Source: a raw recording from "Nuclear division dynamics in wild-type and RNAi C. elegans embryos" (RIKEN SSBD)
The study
A collection of 3D time-lapse DIC recordings of early C. elegans embryos, either wild type or with one gene silenced by RNAi, made to measure nuclear division dynamics.

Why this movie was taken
It is one of the wild-type (N2) recordings, with no gene silenced and no stimulus or treatment stated. It was not chosen for what it shows, so it may be uneventful. Imaging is label-free DIC: there are no fluorescent markers, and grey levels reflect optical relief, not the amount of any molecule. The six panels (three across, two down, in reading order) are six focal planes of the same embryo, 3.5 µm apart, so a nucleus can pass from one panel to the next; the panels are not six embryos or six times. Material between or beyond these planes may be missed. Scale 0.158 µm per pixel. 180 frames, 40 s apart, from 0 to 119.3 min of recording; time since fertilisation is not recorded. Anterior is not marked. Each frame was shrunk and divided by its median brightness, so overall brightness cannot be compared between frames. 20 frames are missing from this copy and appear black; these are gaps, not events.

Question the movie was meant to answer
In an untreated wild-type embryo, when and where do nuclei divide, and how do their number, size and position change over time?

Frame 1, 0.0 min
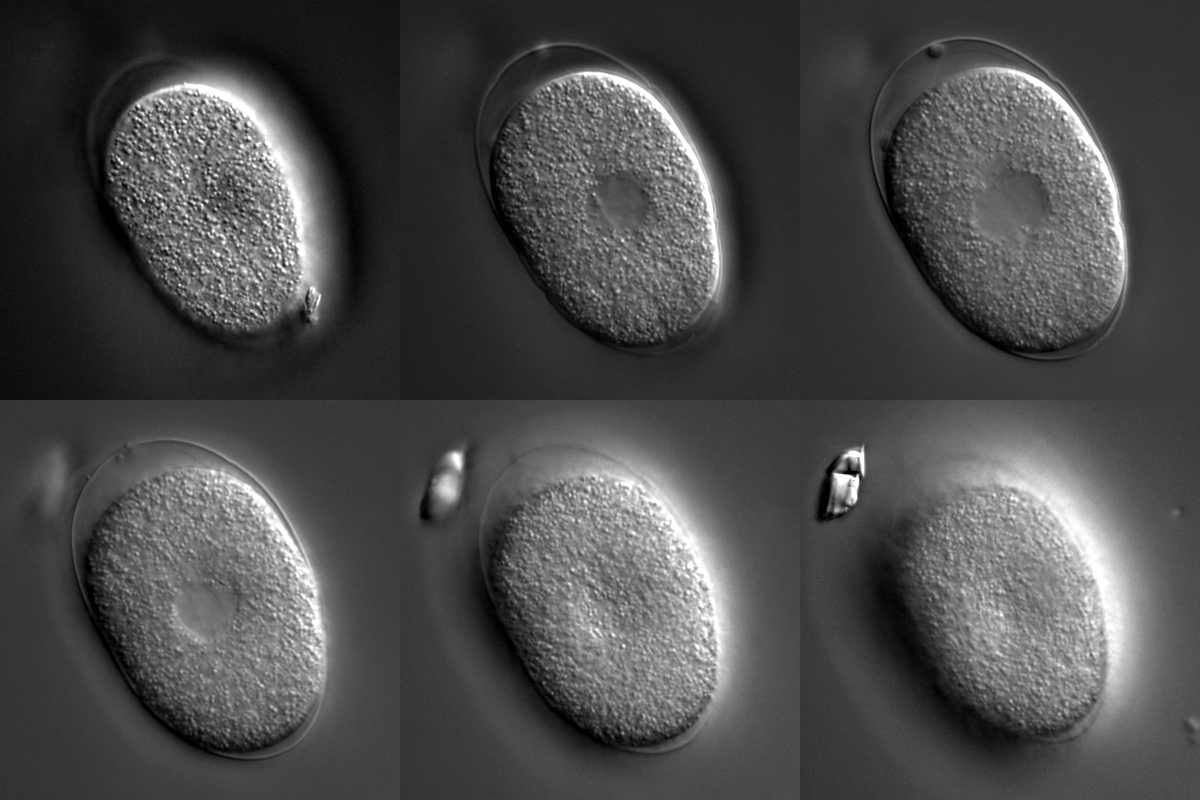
This is a one-cell *C. elegans* embryo, a fertilised egg inside its eggshell, with its cytoplasm packed with yolk and lipid granules that give strong DIC relief. Nuclei and spindle regions exclude these granules, so they appear as smooth areas and can be followed without a label.

In wild-type embryos, the sperm's centrosomes set up the posterior pole and organise microtubules that bring the maternal and paternal pronuclei together. The joined pair then centres and rotates, and cortical dynein pulls the spindle toward the posterior, so the zygote divides into a larger AB and a smaller P1. Later divisions are rapid and asynchronous. This recording follows when and where those nuclei divide, with no gene silenced.

The zygote has not yet cleaved: no furrow or internal cell boundary crosses it in any plane. One granule-free area lies near mid-length and spans the three middle planes, broad and irregular in one and rounder in its neighbours. This is probably the joined, centred pronuclei with their centrosomes, close to first mitosis; two intact nuclear outlines are not clear, so envelope breakdown may already be under way. A small round body under the shell, beside the wider gap at one end, is probably a polar body, making that end tentatively anterior.

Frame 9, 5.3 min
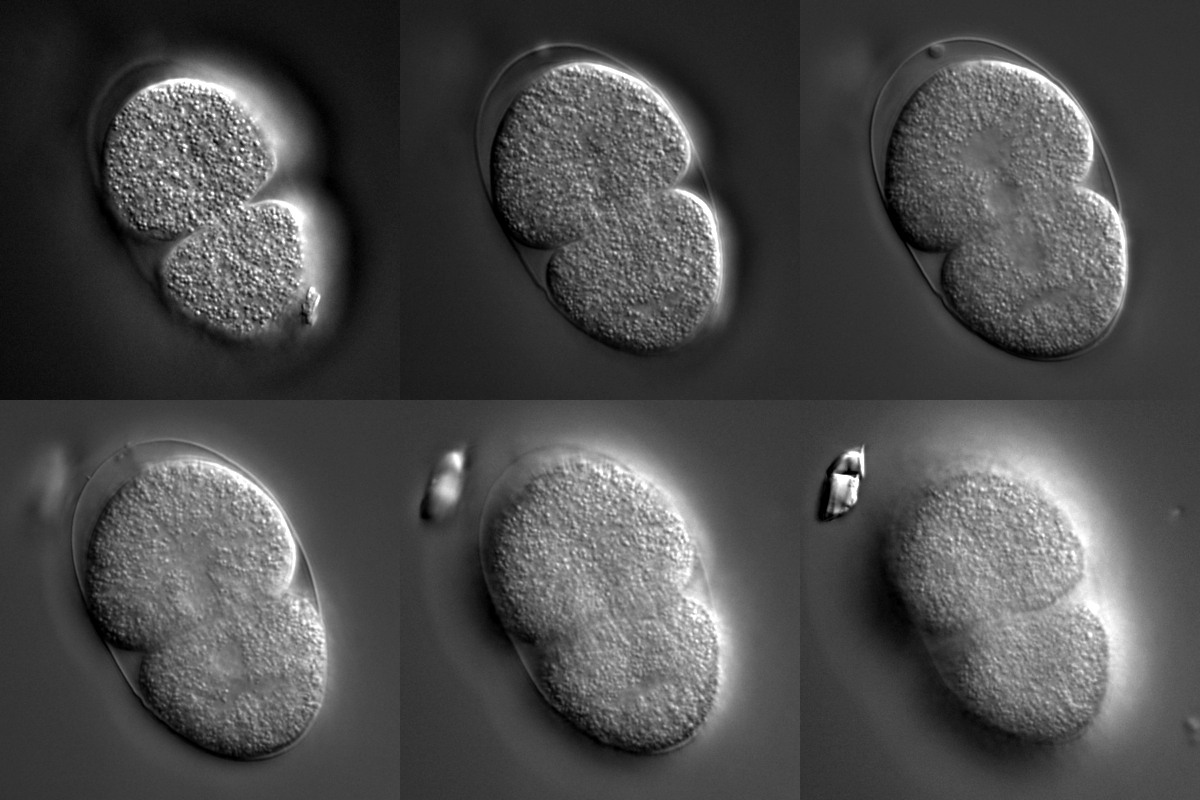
The zygote has gone through its first mitosis and is finishing cytokinesis, splitting unequally into AB and P1. The central clear area faded between 0.7 and 2.0 min as granules closed in, which fits nuclear envelope breakdown and spindle assembly. By 2.7 min a faint smooth streak lay along the long axis, probably the elongating spindle. The cortex was only shallowly notched at 3.3 min but cleft from both sides by 4.7 min, when a boundary already crossed one of the deeper planes. The outer clefts thus formed in under 90 s, presumably driven by an actomyosin ring triggered by RhoA signalling from the anaphase spindle.

The larger daughter lies at the polar-body end, which strengthens the call that this end is anterior. The off-centre cut fits stronger posterior dynein pulling, though the forces are not visible here. Smooth areas now occupy both daughters, the posterior one partly flattened across the axis; these are probably asters and re-forming nuclei. Closure at the core is not clear in the middle planes.

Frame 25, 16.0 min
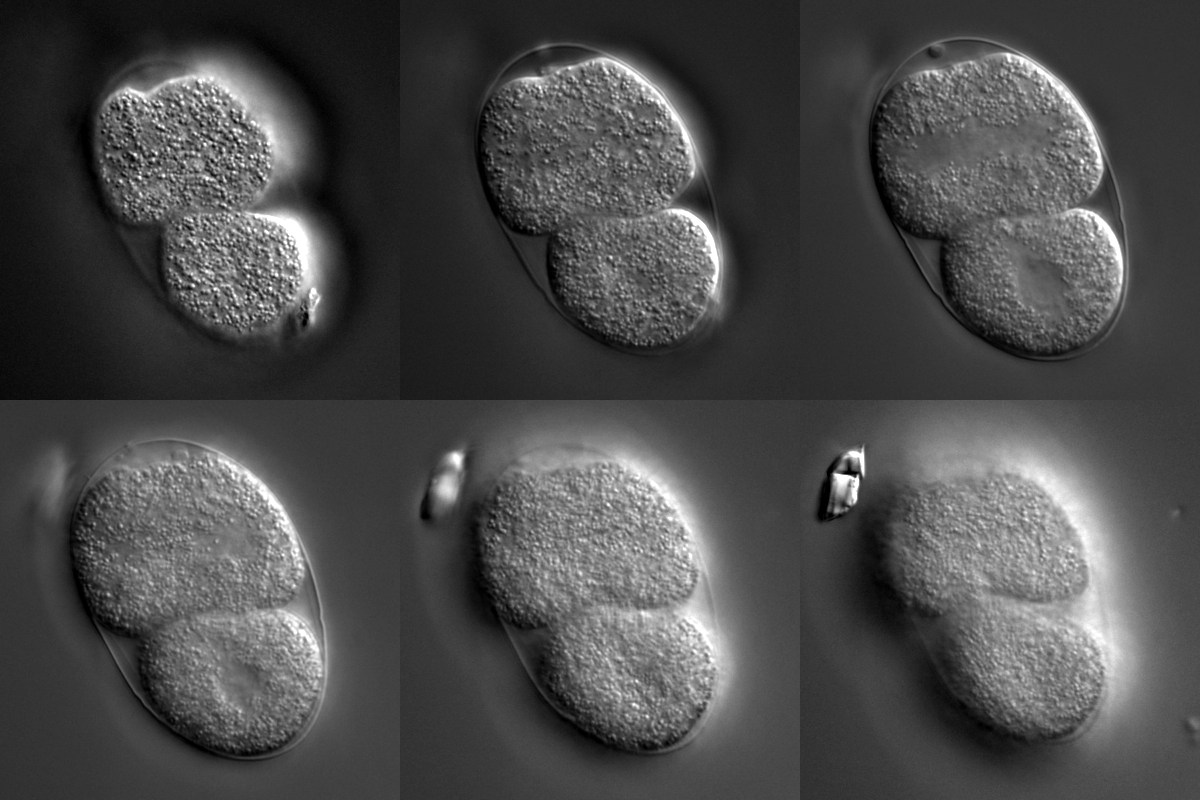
AB has run a whole cell cycle and is now dividing, while P1 lags behind. Cytokinesis finished first: a continuous boundary separates the cells by 7.3 min, each with a smooth round nucleus. AB's nucleus re-formed near that boundary, then moved to the cell centre and swelled by 10.7–12.7 min, presumably through nuclear import and DNA replication, with centrosomal microtubules centring it.

By 14.0 min AB's nuclear outline had become ragged, fitting envelope breakdown. Now a granule-poor band crosses AB and the cell has widened across the embryo's long axis, as expected for a transverse anaphase spindle. A notch in the anterior cortex, facing the middle of that band, is probably the new furrow starting from one side.

P1's clear area stayed round through 14.0 min and has since become elongated and angular, so it is probably just entering mitosis. In other embryos, P1's delay reflects PAR-dependent differences in PLK-1 and CDC-25 and stronger checkpoint activity; its spindle axis is not yet clear here.

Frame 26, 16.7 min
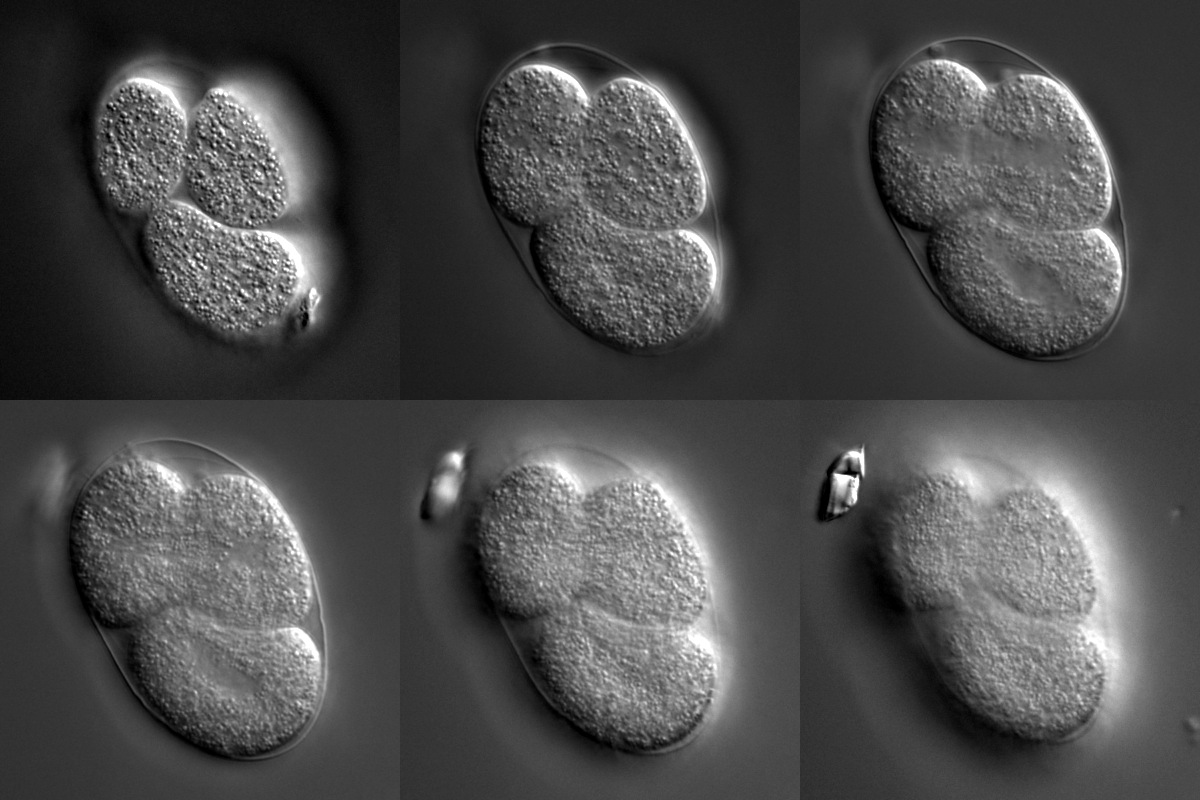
AB is cleaving rapidly into two daughters. In 40 s the shallow anterior notch has become a deep cleft, and in the plane nearest one surface the two halves are already separate. Midway through the embryo the granule-poor spindle region still bridges them, so closure there is not established. The ring is presumably closing eccentrically, leading from the anterior cortex and that outer surface, while anaphase midzone microtubules occupy the remaining bridge.

The daughters are already unequally placed: one reaches farther posteriorly beside P1, while P1 bulges beneath the other. This skew is probably the start of the ABa/ABp arrangement, with the posterior-shifted cell the likely ABp. In other embryos, the elongating AB spindle, confined by the eggshell, drives this displacement.

P1's clear region has lengthened obliquely, closer to the embryo's long axis than AB's spindle, and the cell has lengthened too. This supports P1 being in mitosis, probably assembling or aligning its spindle, but no P1 furrow is visible.

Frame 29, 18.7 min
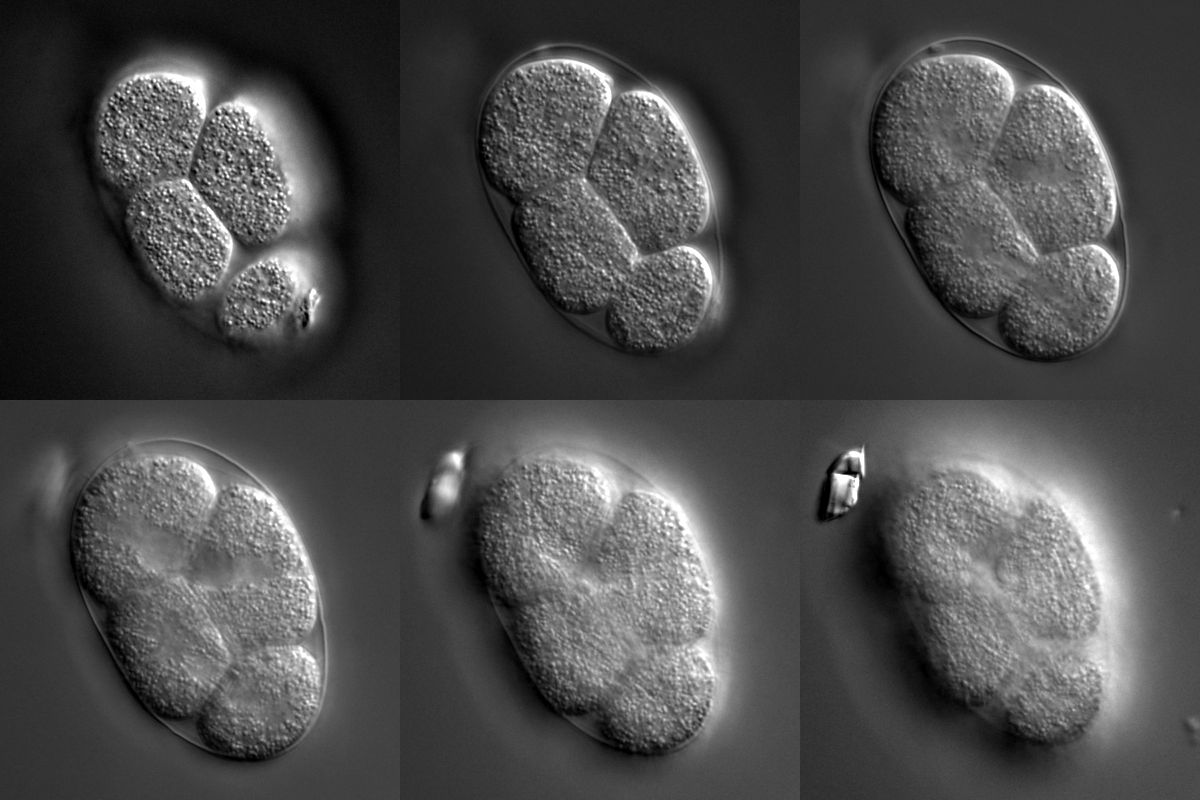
P1 has divided, making a four-cell embryo about two minutes after AB's furrow became obvious. At 17.3 min P1 was still undivided. By 18.0 min it had stretched along the embryo's posterior and indented beside ABp, and 40 s later a boundary separates a larger EMS from a smaller posterior P2. Streaky, granule-poor material still reaches that boundary in the middle planes, probably remnants of the anaphase midzone, so final abscission is not established. The unequal, near-longitudinal cut supports the earlier reading of P1's spindle axis.

AB's cleft has also deepened through the middle planes, and smooth areas flank it, probably re-forming ABa and ABp nuclei with their centrosomal regions.

The cells now form a rhombus: ABp and EMS meet between ABa and P2, which do not touch in these planes. This makes ABp's side dorsal and EMS's side ventral. In other embryos, P2 signals by Notch to ABp and by Wnt to EMS through such contacts.

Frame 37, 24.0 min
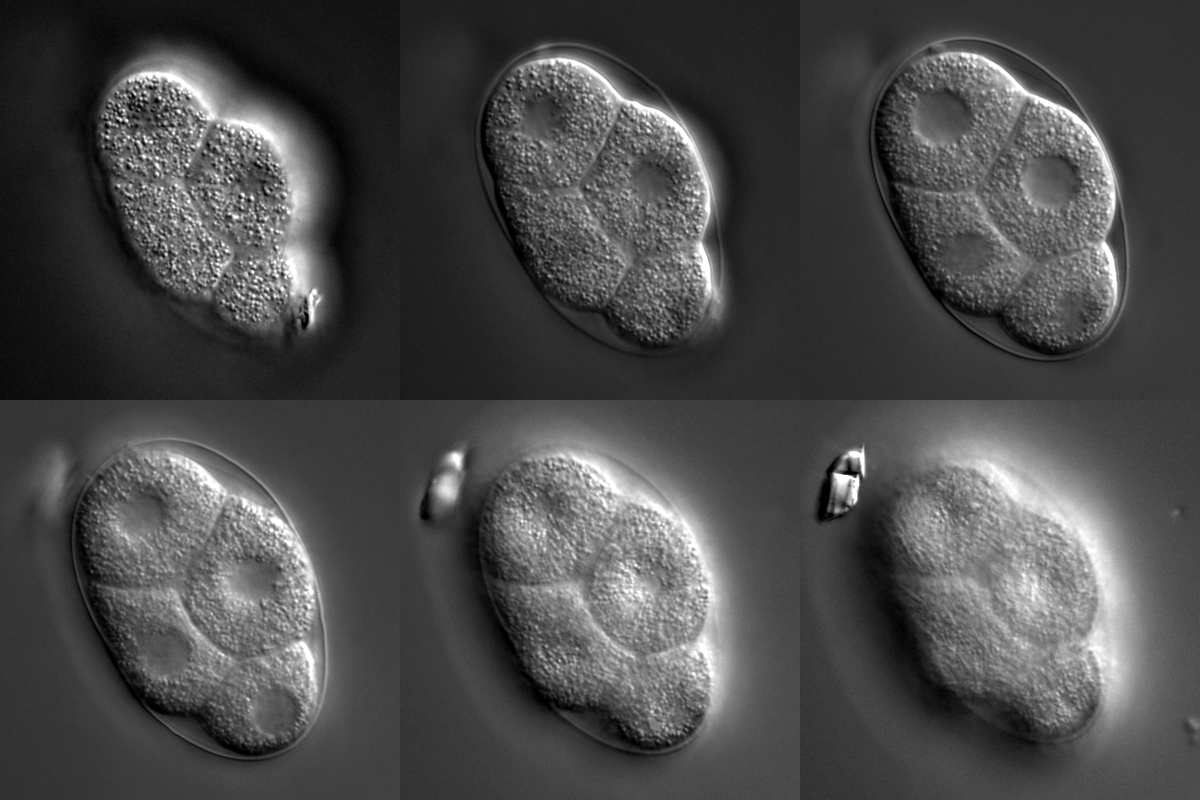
All four cells are now in interphase, and their nuclei have re-formed and are growing. ABa and ABp are in step: each had a clear round nucleus by 20.7 min, near the fourth and fifth planes. These nuclei have since enlarged to nearly 8 µm across and are now sharpest in the third plane. They have therefore moved through the depth of the embryo, toward the surface where AB's cleft had led and away from the last bridge between the daughters. Microtubules from their centrosomes probably centre them while nuclear import and DNA replication swell them.

EMS's nucleus has moved off the P2 boundary toward its cell centre, and P2's now lies farther posterior. Both are smaller and fainter than the AB nuclei, consistent with P1's daughters starting later, though cell size and focal plane may contribute. No envelope breakdown is visible.

Continuous boundaries now separate the cells, supporting completed cytokinesis. The clefts near one surface closed mostly between 21.3 and 23.3 min as the cells flattened together, probably through relaxation of mitotic cortical tension plus cadherin adhesion. The rhombus is unchanged.

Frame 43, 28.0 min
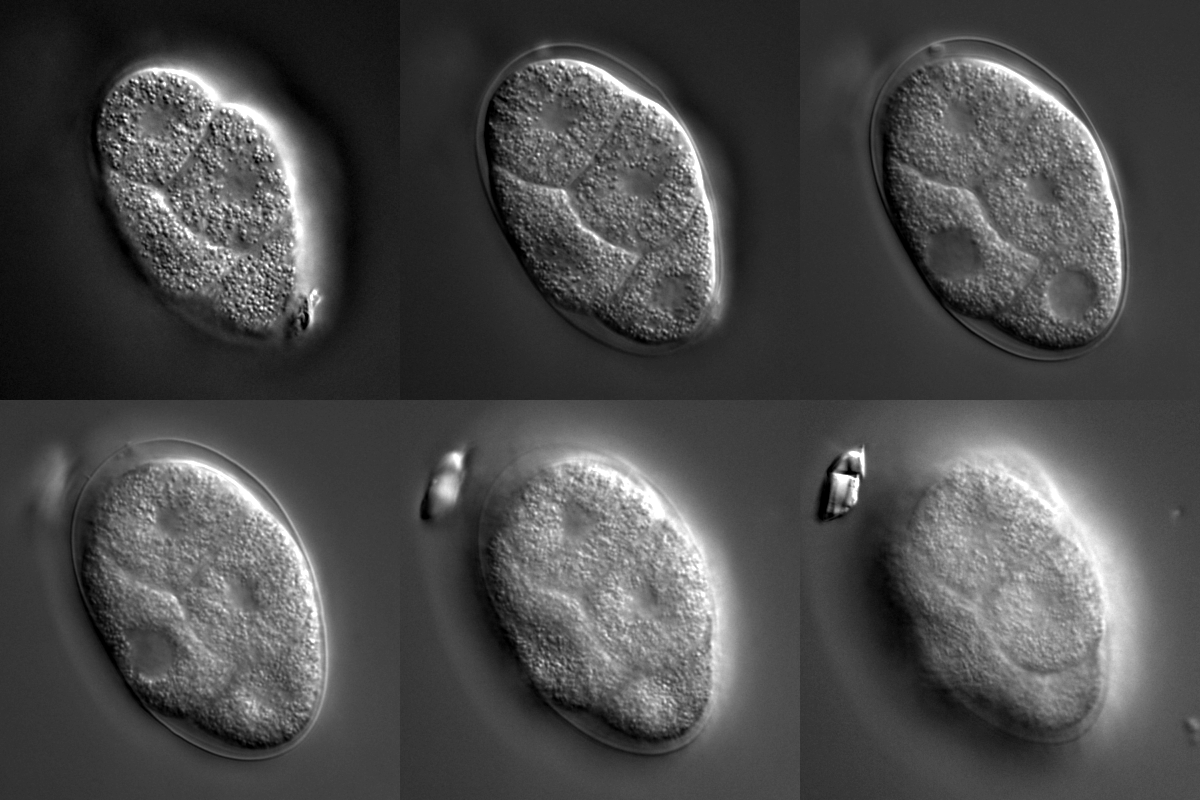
ABa and ABp are now dividing in near synchrony, while EMS and P2 remain in interphase. The AB nuclei were still round and nearly 8 µm across at 26.0 min. Their clear areas have since shrunk in the middle plane, to about 5.5 µm at 27.3 min and 4–5 µm now, as granules closed in. Smooth patches have meanwhile spread into the outermost plane and remain in deeper ones. This fits envelope breakdown followed by spindles running through the imaging depth, with the patches probably being asters at opposite poles and the narrow clear zone between them the spindle. In other embryos these divisions run roughly left-right. Anaphase is likely, but furrows are not established, since their cutting plane would lie nearly parallel to the focal planes.

EMS and P2 nuclei have become larger and sharper, with intact outlines, so P1's descendants still trail AB's. P2's nucleus has also moved one plane shallower and away from the posterior tip.

The notch between ABp and P2 flattened away by about 26.0 min, consistent with continued interphase adhesion. EMS's boundary with the AB cells has since become strongly curved near one surface, perhaps as the AB cells stiffen and lengthen through the depth.

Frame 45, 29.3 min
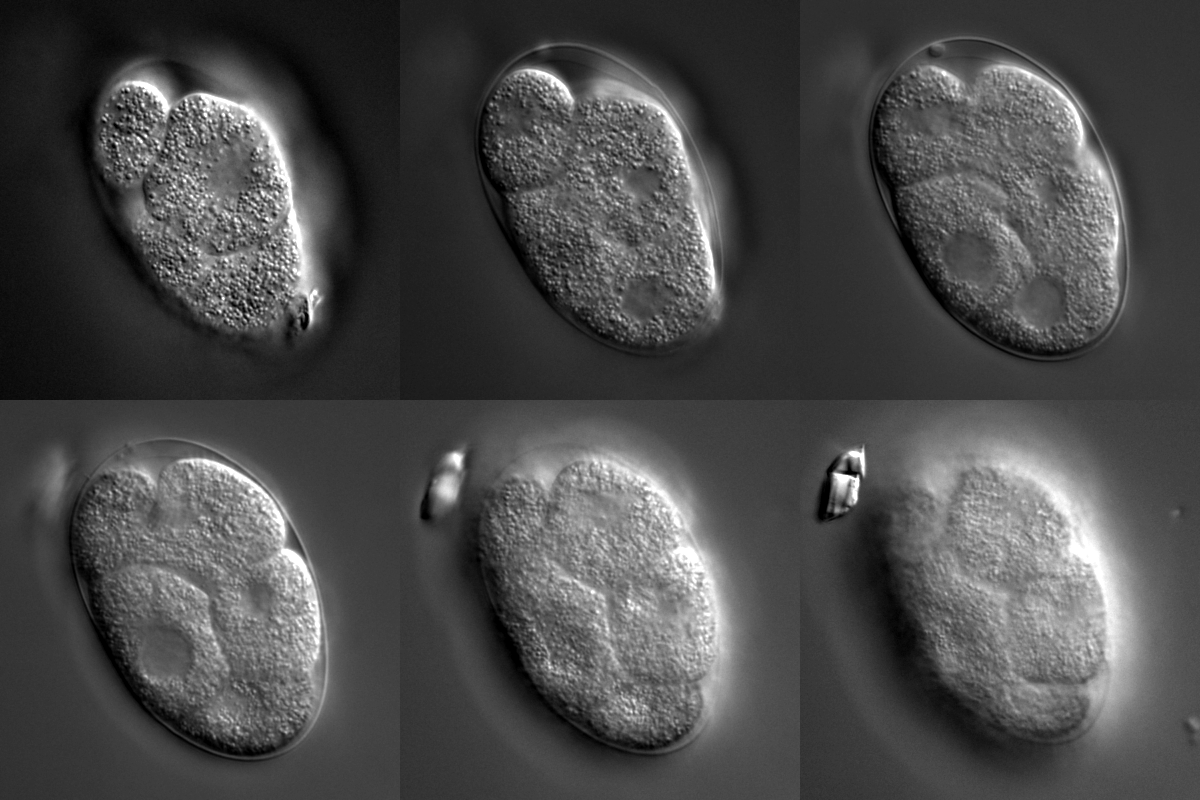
ABa and ABp are now in anaphase to cytokinesis, and their daughters are swinging out of line, creating the embryo's first visible left-right asymmetry. In 80 s, both daughters nearest the first plane shifted anteriorly: ABa's pinched out as a rounded anterior-ventral cell, and ABp's moved up behind it. In deeper planes, ABa's other daughter bulges dorsally, while ABp's lies farther posterior. If the first plane faces the viewer, it is the left side, making these ABal and ABpl, with ABar and ABpr deeper. In other embryos, left daughters also move anteriorly, a skew attributed to chiral actomyosin flows.

An anterior cleft now separates ABa's daughters in the middle planes, but cytoplasm still joins them beneath it. ABp's furrow is not resolved.

EMS and P2 keep intact nuclei. P2's nucleus has moved steadily toward EMS, probably on centrosomal microtubules before mitosis. EMS is bulging between the dividing cells, probably reshaped by their pressure.

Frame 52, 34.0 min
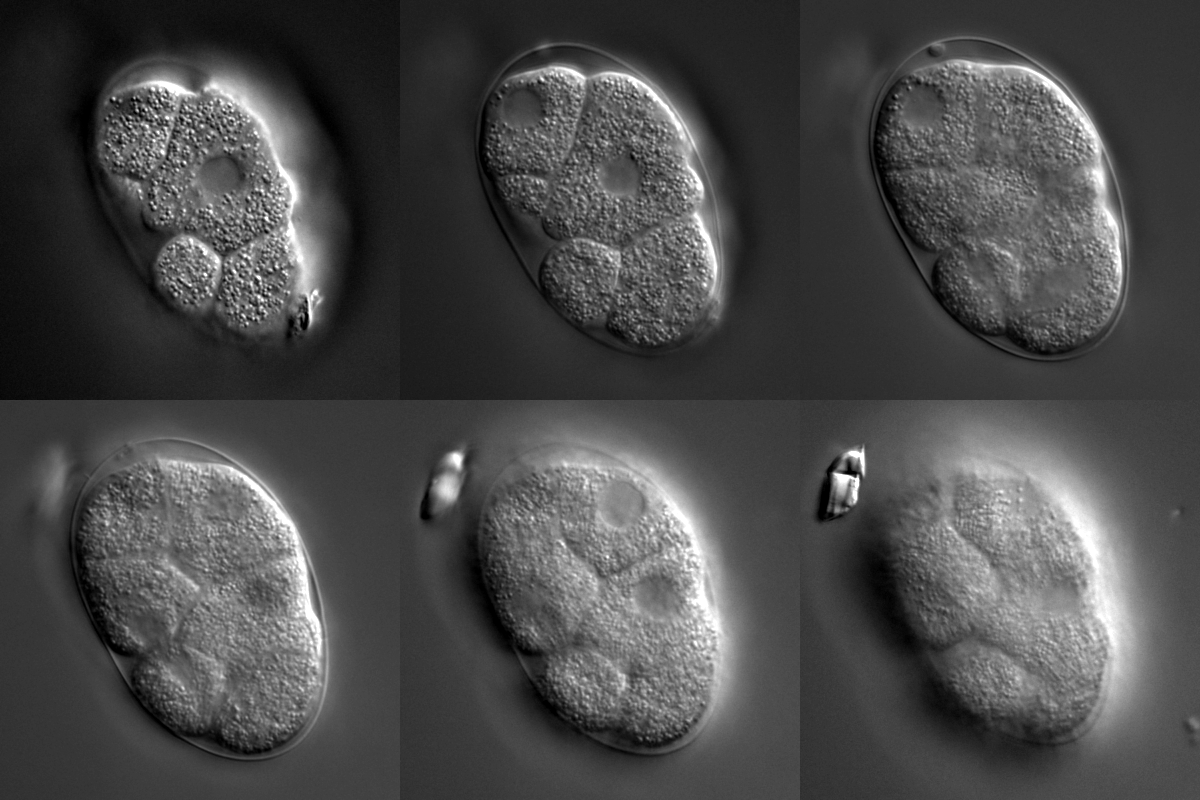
EMS has divided into MS and E while the four AB granddaughters rebuild interphase nuclei, so the embryo now has seven cells. EMS's nuclear outline faded from about 30.0 min and was gone by 30.7 min, fitting envelope breakdown. E then bulged out posterior-ventrally by 32.0 min and rounded up beside P2, and a boundary now separates it from MS in the middle planes. Streaky clear zones flank that boundary, so abscission is unproven. The cut fits a roughly anterior-posterior spindle, which Wnt and Src signals from P2 orient in other embryos.

ABpl's nucleus sharpened by 32.7 min, with ABal's clear by 33.3 min and ABar's and ABpr's in deeper planes. ABal and ABpl nuclei sit farther ventral than their right partners, so the left-right skew persists. The anterior cleft has largely flattened as ABal and ABar adhere.

P2 still trails: its round nucleus has given way to a blurred, elongated clear area, probably early mitosis, without a furrow.

